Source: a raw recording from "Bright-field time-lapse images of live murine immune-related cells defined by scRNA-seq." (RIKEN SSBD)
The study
The depositors filmed single live mouse cells, then isolated them with an automated cell picker and profiled them by single-cell RNA sequencing, which gave each cell its type. One set covers three cell lines (T cell, leukemia, hematopoietic progenitor), apparently imaged as a mixture (inferred from the file name); another covers primary blood mononuclear cells.

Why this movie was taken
It is one of many recordings in a collection linking the label-free appearance of live cells to their sequenced type. This cell was assigned to the T cell line. Greyscale bright field, one focal plane, Nikon Ti2-E, 20x objective; there is no reporter, and brightness is optical contrast that depends on focus. 30 frames, 1 min apart, 0 to 29 min. The field is a 32 x 32 µm crop, enlarged 4x from 100 x 100 pixels (0.08 µm per pixel as shown), so fine detail is limited. The crop seems re-centred on the cell in each frame (inferred): travel across the dish cannot be read, and neighbours may shift because the crop moves. Any other cell in view is of unknown type. No treatment or control is recorded; medium, temperature and substrate are unknown. The movie was not chosen for any event.

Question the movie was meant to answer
What do the shape, outline and internal texture of this cell look like in bright field, and do they change over 29 minutes?

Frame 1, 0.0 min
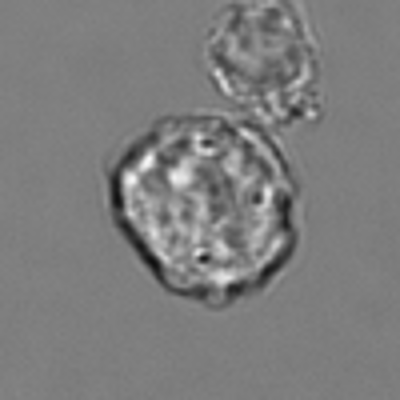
This is a single living cell from a T cell line, later picked and sequenced. In such cells, a thin actomyosin cortex under the plasma membrane holds the body round. Where the cortex contracts, loosens or assembles new actin, the surface can flatten, bleb or push out ruffles within a minute or so. Inside, a large nucleus normally leaves only a narrow rim of cytoplasm for mitochondria, vesicles and lipid droplets. With no reporter, contrast comes from differences in refractive index and from focus, so the movie can test how stable the outline and texture are, not which molecules act.

The cell now looks intact and rounded, about 15 µm across, large for a resting T cell but plausible for a proliferating line. Its edge is continuous but faceted, with straight stretches between corners and a small rounded bump at its lower margin, probably a bleb or short protrusion, suggesting uneven cortical tension. It shows no leading edge or uropod. Several compact, high-contrast granules lie mostly toward the periphery, probably lipid droplets or vesicles; the mottled interior hides any clear nuclear boundary. A smaller cell of unknown type, about 9 µm wide, lies close by, with a granular cluster, possibly blebs or debris, on the side facing this cell. Whether they adhere cannot be told.

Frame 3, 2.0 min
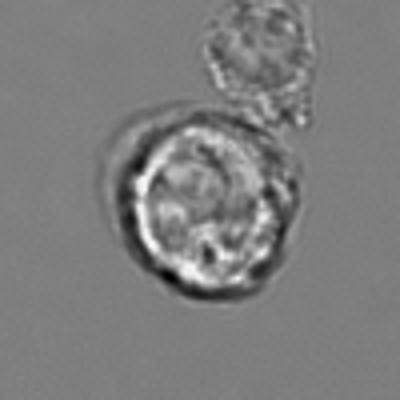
The cell remodels its surface quickly, losing its faceted outline and then extending a thin margin on one side. By 1 min the small bump at the lower edge is gone and the contour is rounder, which fits a retracted bleb or ruffle and a more even cortical tension. At 2 min a smooth, pale crescent, about 2 µm deep and free of visible granules, borders the side away from the neighbour. It is probably a broad bleb filled with cytosol or a thin actin-driven lamella. Its low contrast could also come from the cell tilting, but the neighbour stays similarly sharp, so a field-wide focus shift is unlikely.

Coarse texture now collects along the opposite and lower margins, hinting at asymmetry but not yet polarity. The lower granule stays near its place, while the upper one can no longer be identified. A curved boundary about 5 µm across appears inside, possibly a nuclear fold or a vacuole.

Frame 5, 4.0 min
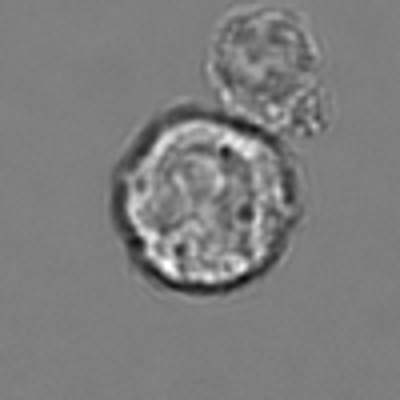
The cell keeps shifting its surface protrusions from one side to another without settling on a front. By 3 min it has withdrawn the pale crescent, leaving only a small spike there, while the opposite flank bulges outward with finely textured cytoplasm. By 4 min that bulge is smoother, leaving a textured band under the membrane and a small point on the edge, and the cell is nearly round again. Such one-minute reversals suit local cortical weakening and re-contraction, as in blebbing, although ruffling or slight rolling could contribute.

Inside, the curved boundary persists and now resembles the edge of a lobe, which fits a folded nucleus better than a passing focus effect, though a vacuole remains possible. Three compact granules stand out; the lower one, if the same, has shifted about 2 µm, by transport, cytoplasmic flow or rotation. The upper granule may be the one lost earlier, now back in focus.

The neighbour's body sits about 1 µm closer and its edge nearly abuts the cell, but adhesion is not shown.

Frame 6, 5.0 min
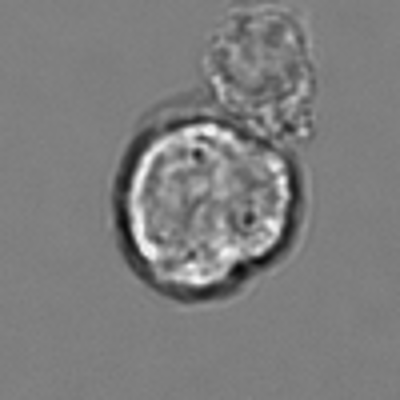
The cell contracts one part of its surface while another part loosens, so its protrusions change place again. The side bulge and its small point are gone, and the textured band beneath them has given way to a rim that follows the edge. Just below, the outline now folds into a notch about 1 µm deep beside a rounded lower lobe, probably where the cortex has tightened locally or between two bulges. A one-sided notch is no evidence of division. A faint, granule-free crescent, 1 to 2 µm deep, now borders the upper margin next to the neighbour, resembling the 2-min one in a new place, so a thin lamella or broad bleb remains likely.

If the granules are the same ones, the upper has moved about 2 µm, the lower about 1 µm, and the flank granule hardly at all, which argues against simple in-plane rotation; flow, transport or tilting could explain it. The curved internal boundary is no longer distinct, weakening the case for a fixed nuclear lobe.

The neighbour has lengthened slightly, and its granular cluster lies close to the cell; adhesion remains unproven.

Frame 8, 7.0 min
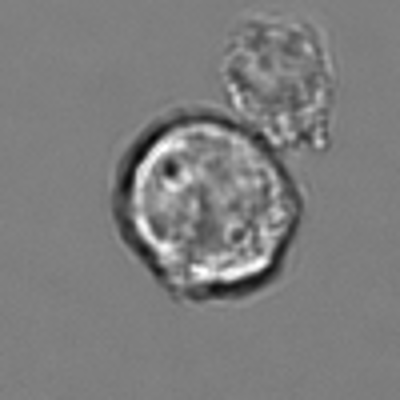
The cell goes on swapping protrusions, and its organelles appear to sit unevenly around the nucleus. By 6 min the notch and the pale crescent have gone, so both were short-lived, and the flank beyond the flank granule has bulged outward with finely textured cytoplasm. By 7 min that bulge has narrowed to a blunt corner, while the lower margin opposite forms another, giving a faceted outline again. Local cortical tightening beside softer patches would explain this; ruffling remains possible.

At 6 min a smoother area about 9 µm wide lies off-centre, with coarse texture banked along the flank and lower side. It is probably the nucleus with organelles pushed aside, but its border fades by 7 min, so focus or tilt may contribute.

If the granules are the same, the upper and flank ones hold still until 6 min, then shift about 2.5 and 1.5 µm in opposite senses around the cell, again unlike in-plane rotation. The neighbour's granular cluster still abuts the cell; adhesion is unproven.

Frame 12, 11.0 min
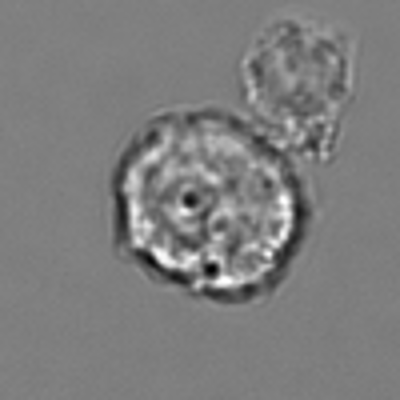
The cell keeps remodelling its cortex, now over a wider stretch of surface. The flank corner has flattened by 8 min, when a faint crescent briefly borders the margin away from the neighbour; the lower corner is still there and goes by 9 min. By 10 min the side away from the neighbour swells broadly, ending in a step on the edge; by 11 min a similar step lies about 3.5 µm farther along. If it is the same one, a bleb probably spread sideways as membrane peeled from the cortex, as in the circling blebs known from other rounded cells. One interval cannot separate this from two bulges. Width stays near 15 µm, so no general swelling is evident.

The upper granule drifts unsteadily inward, about 3 µm net. A dense granule sharpens near the lower margin at 10 min and stays. A faint spot was there at 9 min, so it probably moved into focus rather than formed anew. A curved boundary reappears beside the upper granule at 8 min, reviving the nuclear-fold or vacuole idea, though by 11 min the rings around that granule may be diffraction.

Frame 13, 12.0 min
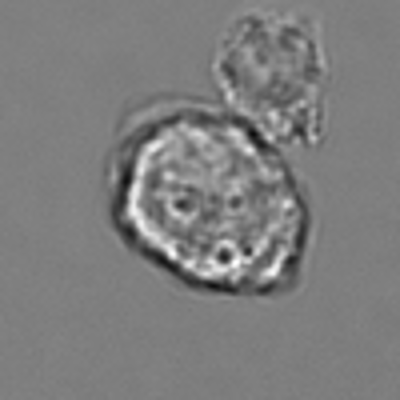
The cell pushes out its broadest thin margin so far while its body becomes more angular. A pale, granule-free crescent, up to about 2 µm deep and 12 µm long, now wraps the upper margin up to the neighbour. The body's own outline continues beneath it, as if membrane had lifted off a cortex left in place, so a broad, shallow bleb is likely, but a thin lamella would look similar.

The step on the edge has gone, leaving a straight stretch of about 8 µm beside a blunt corner roughly opposite the crescent. The crescent may continue the earlier sideways-spreading bulge or be new, so circling remains unproven. Opposed protrusions without visible elongation do not establish a front.

Inside, the dense lower granule lies about 1.5 µm farther inward, the upper one blurs, and a small dark granule appears beside the lower one, fitting organelle movement through the focal plane. The neighbour's body shifts about 2 µm, its cluster less, but the cluster still abuts the cell.

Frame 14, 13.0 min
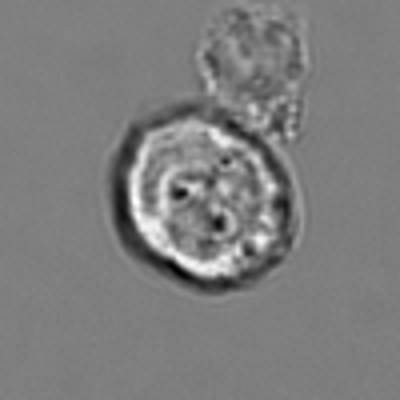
The cell withdraws its broad pale crescent and blunt corner within one minute and becomes rounder, probably as the cortex re-forms under lifted membrane and tightens more evenly. Retraction of a thin lamella would look much the same. Only a faint rim about 1 µm deep remains, on the flank below the neighbour. The thicker edge contrast suggests a taller, more spherical cell; tilt or a slightly different focal level could contribute, although the neighbour looks little changed.

Inside, the dense lower granule, if the same one, lies about 2.5 µm farther inward, while the granule on the opposite side shifts only about 1 µm and sharpens. Such unequal movement fits cytoplasmic flow during rounding, transport or tilt. A curved boundary returns beside the sharper granule and extends beyond its immediate halo, favouring a nuclear fold or vacuole edge over diffraction alone.

The neighbour's body and cluster shift together by about 1.5 µm, possibly through re-centring, and remain against the cell; attachment is still unproven.

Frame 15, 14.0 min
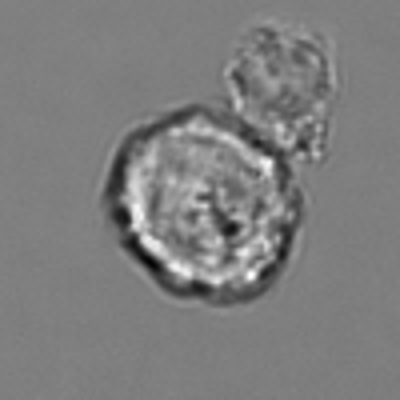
The cell's rounding was brief: within a minute its surface has broken up into several small lobes, as if cortical tension had become patchy around much of the edge. Shallow notches now separate low bulges along the lower margin and the side away from the neighbour, and the flank below the neighbour pushes out where only a faint rim lay before. Several small blebs at once would explain this, as would ruffles. The darker edge has thinned as the outline widened by about 1 µm, which fits a partial loss of the taller, rounder shape.

The dense lower granule moves only about 1 µm toward the flank, while the opposite granule and the curved boundary around it both vanish. Their joint loss weakens my 13-min preference for a nuclear fold or vacuole; the arc may have been focus-dependent contrast tied to the granule.

The neighbour's body and cluster move together by about 2.5 µm, largely along the cell's edge, and stay beside it. The neighbour keeps its internal pattern and does not turn, so it appears to slide relative to the cell rather than roll; attachment is unproven.

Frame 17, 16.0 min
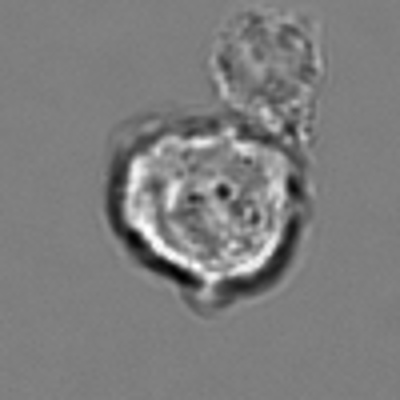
The cell first evens out its surface, then pushes a discrete bleb from its lower margin. By 15 min most of the small lobes have merged into a smoother outline with a thick, dark edge, so cortical tension had probably become more even. One minute later a rounded protrusion about 4 µm wide and 2 µm deep projects near the earlier notch. It joins the body at a short gap in the dark edge, which suggests cytoplasm pushed out through a local weakness in the cortex; a ruffle is less likely. A pale crescent also lifts along the upper margin away from the neighbour, perhaps a second, shallower bleb.

The dense granule, if the same, moves nearly 3 µm toward the cell centre, partly a re-centring effect. A smooth arc shows at 15 min and at 16 min bounds a region roughly 8 µm wide, without ringing any one granule. This revives the nuclear boundary I doubted at 14 min, with granules perhaps above or below it.

The neighbour hardly moves until 15 min, then shifts over 1 µm with its cluster, plausibly from re-centring; it stays beside the cell.

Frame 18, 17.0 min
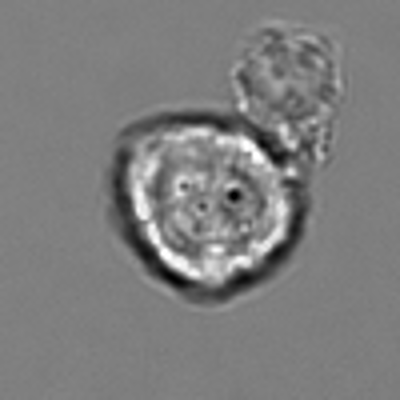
The cell takes back its discrete bleb within a minute and restores a nearly continuous edge. The lower protrusion's narrow neck is gone, leaving a blunt corner about 1 µm shallower, with the dark edge closed around it. A smooth patch about 2 µm wide lies just inside. That probably marks where the cortex re-formed and the bleb's cytoplasm was drawn back or merged with the body. The upper crescent has also shrunk to a corner, so a longer-lived lamella there looks less likely.

Inside, the dense granule shifts only about 1 µm, while two small ringed granules sharpen and the cluster near the flank fades, which fits organelles changing depth. Curved boundaries now lie on both sides of a region about 8 to 9 µm wide, strengthening the nuclear interpretation, though the outline is incomplete.

The neighbour and its cluster shift together by nearly 2 µm along the cell's flank, where the dark edge is interrupted beside the cluster. Contact is likely, but adhesion is unproven.

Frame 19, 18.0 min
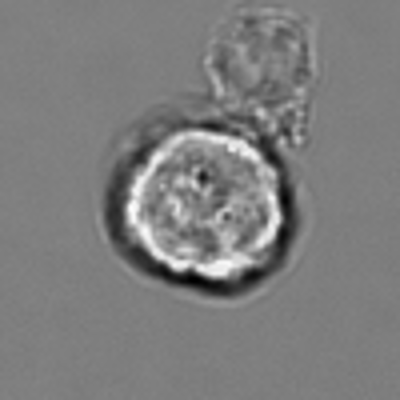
The cell throws out a broad thin margin again while its main body draws into a rounder, more compact shape. A faint crescent, 2 to 3 µm deep and over 10 µm long, now wraps the side away from the neighbour and the upper margin up to it. The body's edge continues beneath, as at 12 min. Its return where a crescent shrank a minute ago suggests a persistently weak patch of cortex that blebs repeatedly. Faint mottling inside makes a ruffling lamella a stronger alternative than for the earlier smooth crescents.

The smooth patch left by the lower bleb has gone and the edge there is thick, fitting completed cortical repair, with only a small notch remaining.

The nuclear-like outline is lost again, so it stays tentative. The dense granule, if the same, shifts nearly 3 µm in the same direction as the neighbour, which moves a little over 2 µm, so re-centring may explain much of its movement but probably not all. The flank edge has closed where it was interrupted beside the cluster, which now lies nearer the upper margin, arguing against a fixed attachment there.

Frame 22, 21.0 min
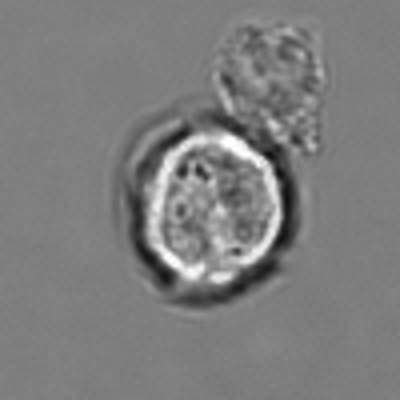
The cell keeps returning to the same two stretches of surface, which suggests lastingly weak cortex there rather than random protrusion. By 19 min the broad crescent has mostly withdrawn, leaving a rounder body with a blunt lower corner. At 20 min a small margin lifts again along the upper side, while the flank below the neighbour briefly roughens. By 21 min the crescent is back, about 2 µm deep and over 10 µm long, and the lower edge bulges between two shallow notches, near the 16-min bleb. Cortical repair there was therefore not lasting. The body inside has narrowed by 1 to 2 µm, so contraction may be driving cytoplasm into both sites; a ruffling lamella remains possible for the crescent.

One granule, if the same, moves over 3 µm toward the lower margin, mostly while the neighbour barely shifts, so re-centring cannot explain it. Others gather on the crescent side. A pale band now crosses the interior, perhaps a nuclear cleft, but no stable nuclear outline appears. The neighbour remains alongside.

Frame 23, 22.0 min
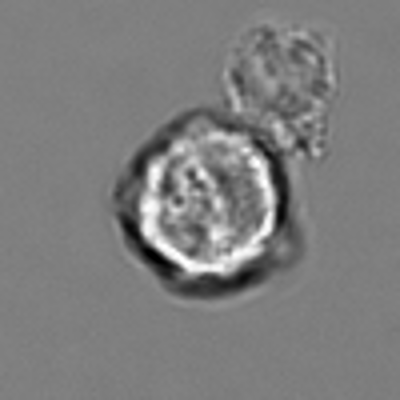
The cell gathers its broad crescent into separate protrusions and opens a new one on the flank below the neighbour. The smooth crescent has given way to two blunt corners, one at the upper margin and one on the side away from the neighbour, with a straighter edge between them. The cortex there has probably re-formed and tightened along the middle while its ends stayed loose. The new protrusion is pale, about 2 µm deep, and lies where the dark edge is interrupted, just beyond the notch seen at 21 min. This suits a fresh bleb, though a ruffle is possible. The lower bulge persists, but the bright edge beneath it has closed, suggesting partial cortical repair.

Three granules, if the same, shift only about 1 µm and stay on one side of the pale band, while the lower granule fades. The band's persistence beside a smoother region, about 4 by 8 µm, modestly supports a nuclear border or cleft. The neighbour's small shift could be re-centring.

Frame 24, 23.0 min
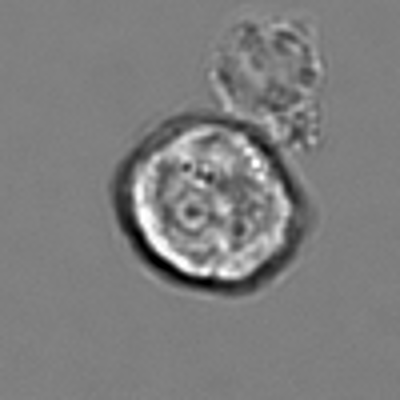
The cell draws its scattered protrusions back into one rounder body, probably as cortex re-forms under the lifted membrane and tension evens out. Both blunt corners, the lower bulge and the protrusion on the flank below the neighbour are gone, leaving only a faint rim higher on that flank. The main body widens by 1 to 2 µm while the overall outline stays near 15 to 16 µm, so cytoplasm has probably returned from the blebs rather than the cell swelling. Near the former flank protrusion, a pale line lies inside the new edge with finely textured cytoplasm beyond it. It may be a remnant of the old cortex, with the bleb absorbed into the body, though organelles could look similar.

One granule, if the same, shifts about 1 µm and gains broad rings, fitting a change in depth. A dark granule now appears within the smoother region and the pale band is fragmented, weakening the nuclear-border reading. The neighbour shifts about 1 µm but stays alongside.

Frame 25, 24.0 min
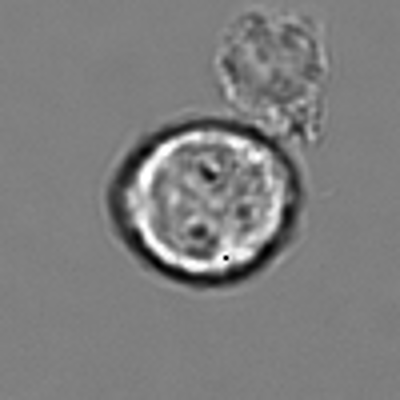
The cell tightens into a more compact body, probably because its re-formed cortex is now contracting more evenly. A thick, nearly continuous edge surrounds it, and the outline has shortened by about 1 µm along the axis toward the neighbour while its width hardly changes. This fits cytoplasm gathering into a taller, rounder cell, although a small focus change would also thicken the edge. The edge still bulges slightly on the side away from the neighbour, and a thin strip, about 1 µm deep, lines the upper flank, so tension is not uniform. The pale line and textured band inside the lower flank have merged into the edge, fitting absorption of the old bleb.

The ringed granule, if the same, loses its broad rings and moves about 1.5 µm toward the lower margin. The flank granule shifts about 1 µm the opposite way, favouring flow, transport or tilt over re-centring. The pin-sharp dot in the bright lower edge is probably pixel overflow, not an organelle. No nuclear outline is clear, and the neighbour stays alongside.

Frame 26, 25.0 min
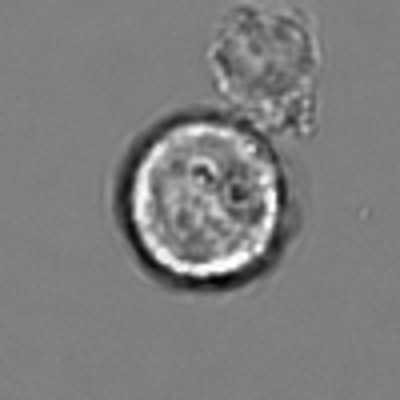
The cell carries its rounding further and lets out only one shallow protrusion, as if cortical tension were now even over most of its surface. The bulge away from the neighbour has been drawn in, so the main body is about 2 µm narrower across that axis and about 1 µm longer the other way, making it nearly circular. This reads as a shape change rather than shrinkage. On the flank below the neighbour, a faint, granule-free crescent about 1.5 µm deep and 5 to 6 µm long now lies outside the continuous dark edge. It probably is a shallow bleb at a site that has protruded before, perhaps fed by cytoplasm squeezed from the body, though a thin lamella would look similar.

The flank granule, if the same, darkens and moves about 1.5 µm toward the neighbour. The upper one stays nearly in place but changes to a curved dark-and-bright pattern, and the lower one fades, which fits organelles changing depth or orientation. No nuclear border is clear. The neighbour's shift of just under 1 µm could be re-centring.

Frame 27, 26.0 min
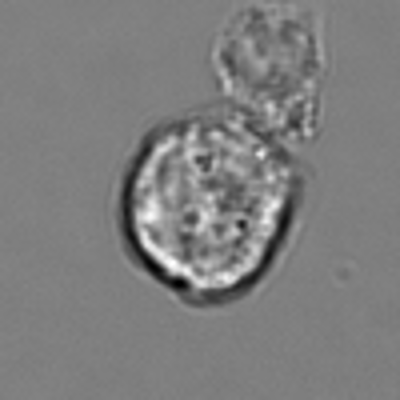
The cell loses its compact, rounded state within a minute, as its cortical tension becomes uneven again and the surface loosens at both ends. Counting the new margin, it lengthens by about 1.5 µm along the axis roughly toward the neighbour while its body stays near 14 µm wide, and the thick edge breaks up on the neighbour's side, which fits a partly flattened body better than growth. A pale margin 1 to 2 µm deep lifts along the upper side up to the neighbour. At the lower end, a low bulge protrudes beside a sharp notch, near the 16- and 21-min protrusions. Both sites have yielded before, supporting recurrently weak cortex, though ruffling remains possible above. The flank crescent is gone, and the dark edge there now lies slightly farther out, so that bleb may have merged into the body.

The upper granule shifts about 1 µm. The flank granule, if the same, moves about 2.5 µm toward the lower margin while the neighbour barely shifts, so cytoplasmic flow, transport or tilt is likelier than re-centring. No nuclear border is clear.

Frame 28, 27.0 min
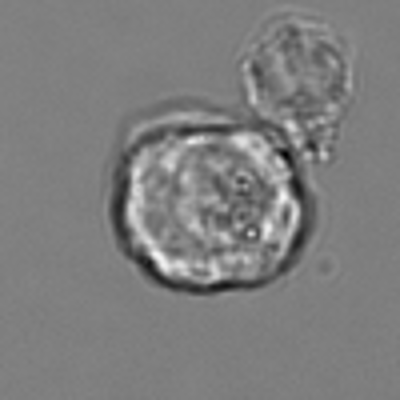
The cell reshapes at nearly the same overall size. Its body shortens by about 1 µm along the axis that had lengthened and widens across it by about 2 µm, which suggests redistributed cortical tension rather than growth. The faint upper margin becomes a clear crescent about 2 µm deep and 9 to 10 µm long, above a now continuous body edge. This suits another broad bleb at that recurrently weak site, although a thin lamella remains possible. The lower bulge and sharp notch have smoothed out, while the flank below the neighbour bulges outward with granular cytoplasm beneath it.

An oval region about 8 µm wide is outlined by arcs on both sides, much as at 16 and 17 min, so a nucleus is again plausible. One granule, if the same, switches from a dark to a bright centre while shifting only about 1 µm, fitting a depth change.

The neighbour and its cluster move about 2.5 µm along the cell's edge and turn by roughly 10 degrees in the same sense. Re-centring alone could not turn the neighbour, so it has pivoted or rolled beside the cell; adhesion remains unproven.

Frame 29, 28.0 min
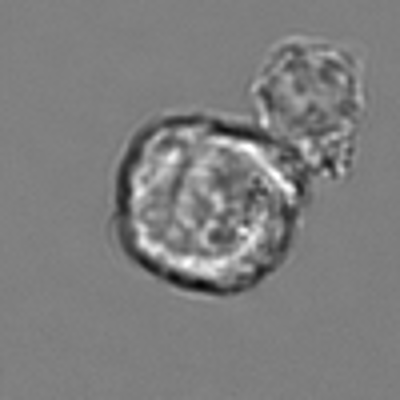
The cell takes its upper crescent back into the body while loosening the flank beside and below the neighbour, so the weak stretch of cortex has again changed sides. The pale margin is gone, and a thick dark edge there lies slightly farther out, ending in a small step. This fits new cortex forming under a bleb and the bleb merging with the body, though a retracted lamella could look similar.

On the flank, a bright arc continues the rounded body's contour inside the outline, with finely textured cytoplasm bulging 1 to 2 µm beyond it. As at 23 min, it may be old cortex with a bleb outside, or simply a nuclear edge. Near the neighbour a straight bright line borders a textured wedge, either a protrusion or overlap by the neighbour's cluster.

The dark granules gather about 1 µm closer to the flank while the bright one shifts slightly the opposite way, favouring flow or transport. A dark curved line on the far side may be a nuclear fold. The neighbour and cluster shift together by nearly 2 µm and stay alongside.

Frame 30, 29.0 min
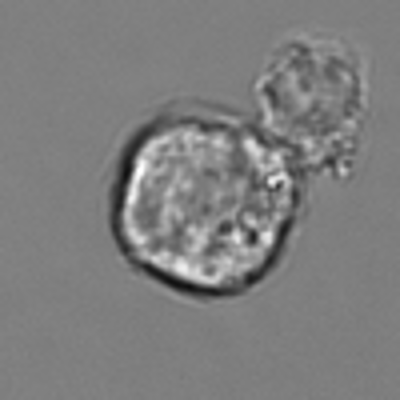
The cell restores a continuous edge along its loosened flank and lifts its upper margin again, so the weak stretch of cortex has switched back within a minute. The bright arc inside the flank is gone and a dark edge closes around the granular cytoplasm, fitting a bleb absorbed under new cortex. My nuclear-edge alternative there looks weaker, although the slightly blurrier neighbour means a focus change may contribute. A faint crescent, about 1.5 µm deep and 8 µm long, returns above, where protrusions have recurred; a thin lamella remains possible.

Two dark granules lie near the flank, one where a bright spot was, fitting a depth change. The curved line I called a possible nuclear fold has vanished, so it was probably transient. The neighbour barely moves and remains alongside.

Across 29 minutes the cell stays about 15 µm wide and never forms a lasting front; its outline and texture change from minute to minute, most simply through repeated blebbing and organelles moving in depth.

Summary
A round T-line cell normally balances an actomyosin cortex under tension against internal pressure. Where the cortex weakens, membrane can lift as a bleb, until new cortex forms beneath it and pulls it back. In other cells a bleb grows in 10 to 30 s and retracts in 1 to 2 min (PMC4632591), so one frame a minute catches each only once or twice. This cell behaved in keeping with that cycle, though thin ruffling lamellae could explain some protrusions. It began faceted with a small bump at its lower margin, which was gone by 1 min. Pale crescents rose along the upper margin at 2, 5, 8, 12, 16, 18, 20 to 21, 27 and 29 min, most without visible granules, and usually shrank or changed form within a minute. A discrete lower bleb appeared at 16 min and was largely withdrawn by 17 min. The edge was thin at 10 to 12 min, thickened briefly at 13 min, stayed mostly thick from 15 to 25 min and thinned again by 27 min. Granules shifted unevenly and went in and out of contrast, fitting organelle movement or tilt. The smaller neighbour stayed alongside. The cell formed no lasting front and did not divide.

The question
The movie answers the question clearly for shape and outline, and partly for texture. The cell is round to faceted, about 15 µm across, with a dark edge that varies in thickness and continuity. Its size class and general roundness persist, but its contour changes from minute to minute: faceted at 0 min, bleb-bearing at 16 min, nearly circular at 25 min, crescent-bearing at 29 min. The interior is mottled with a few compact granules, sparse and distinct at 17 and 24 min, more crowded toward one flank at 29 min. Its pattern changes far more per minute than the neighbour's usually does, so field-wide focus drift is not the main cause. One focal plane still cannot separate real rearrangement from depth changes or tilt of this cell, and the nucleus is only suggested (16, 17, 27 min). One cell cannot show which features mark the T-cell type.

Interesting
1. The pale crescents keep rising from one stretch of the upper margin, beginning beside the neighbour; the lower margin also protrudes repeatedly (16, 21, 26 min). Weak cortex may persist there, or contact may influence it. A lone cell of the same line in another recording also reshapes its outline, so a neighbour is not needed for reshaping as such. Confidence is moderate for recurrence and low for cause, since the cell could rotate between frames. Image membrane and F-actin every few seconds, with and without a neighbour: in a bleb, membrane should lift before actin arrives.

2. The cell spends about ten minutes (15 to 25 min) mostly compact with a thick edge, between looser periods, yet crescents arise in both states. Whole-cell cortical tension may vary slowly while local weak spots bleb independently. The neighbour's contrast does not follow the edge, so cell height is a likelier confounder than field focus. Confidence is moderate. Combine z-stacks and a myosin reporter with mild myosin inhibition, which should reduce the compaction.

3. The neighbour keeps a nearly constant distance, centre to centre 10 to 12 µm, while moving back and forth along the edge, by about 2.5 µm without turning at 14 min and with a turn of about 10 degrees at 27 min. This could be loose adhesion, or chance proximity to a damaged or dying cell. Confidence is low. Test with a viability dye, annexin V and gentle flow.

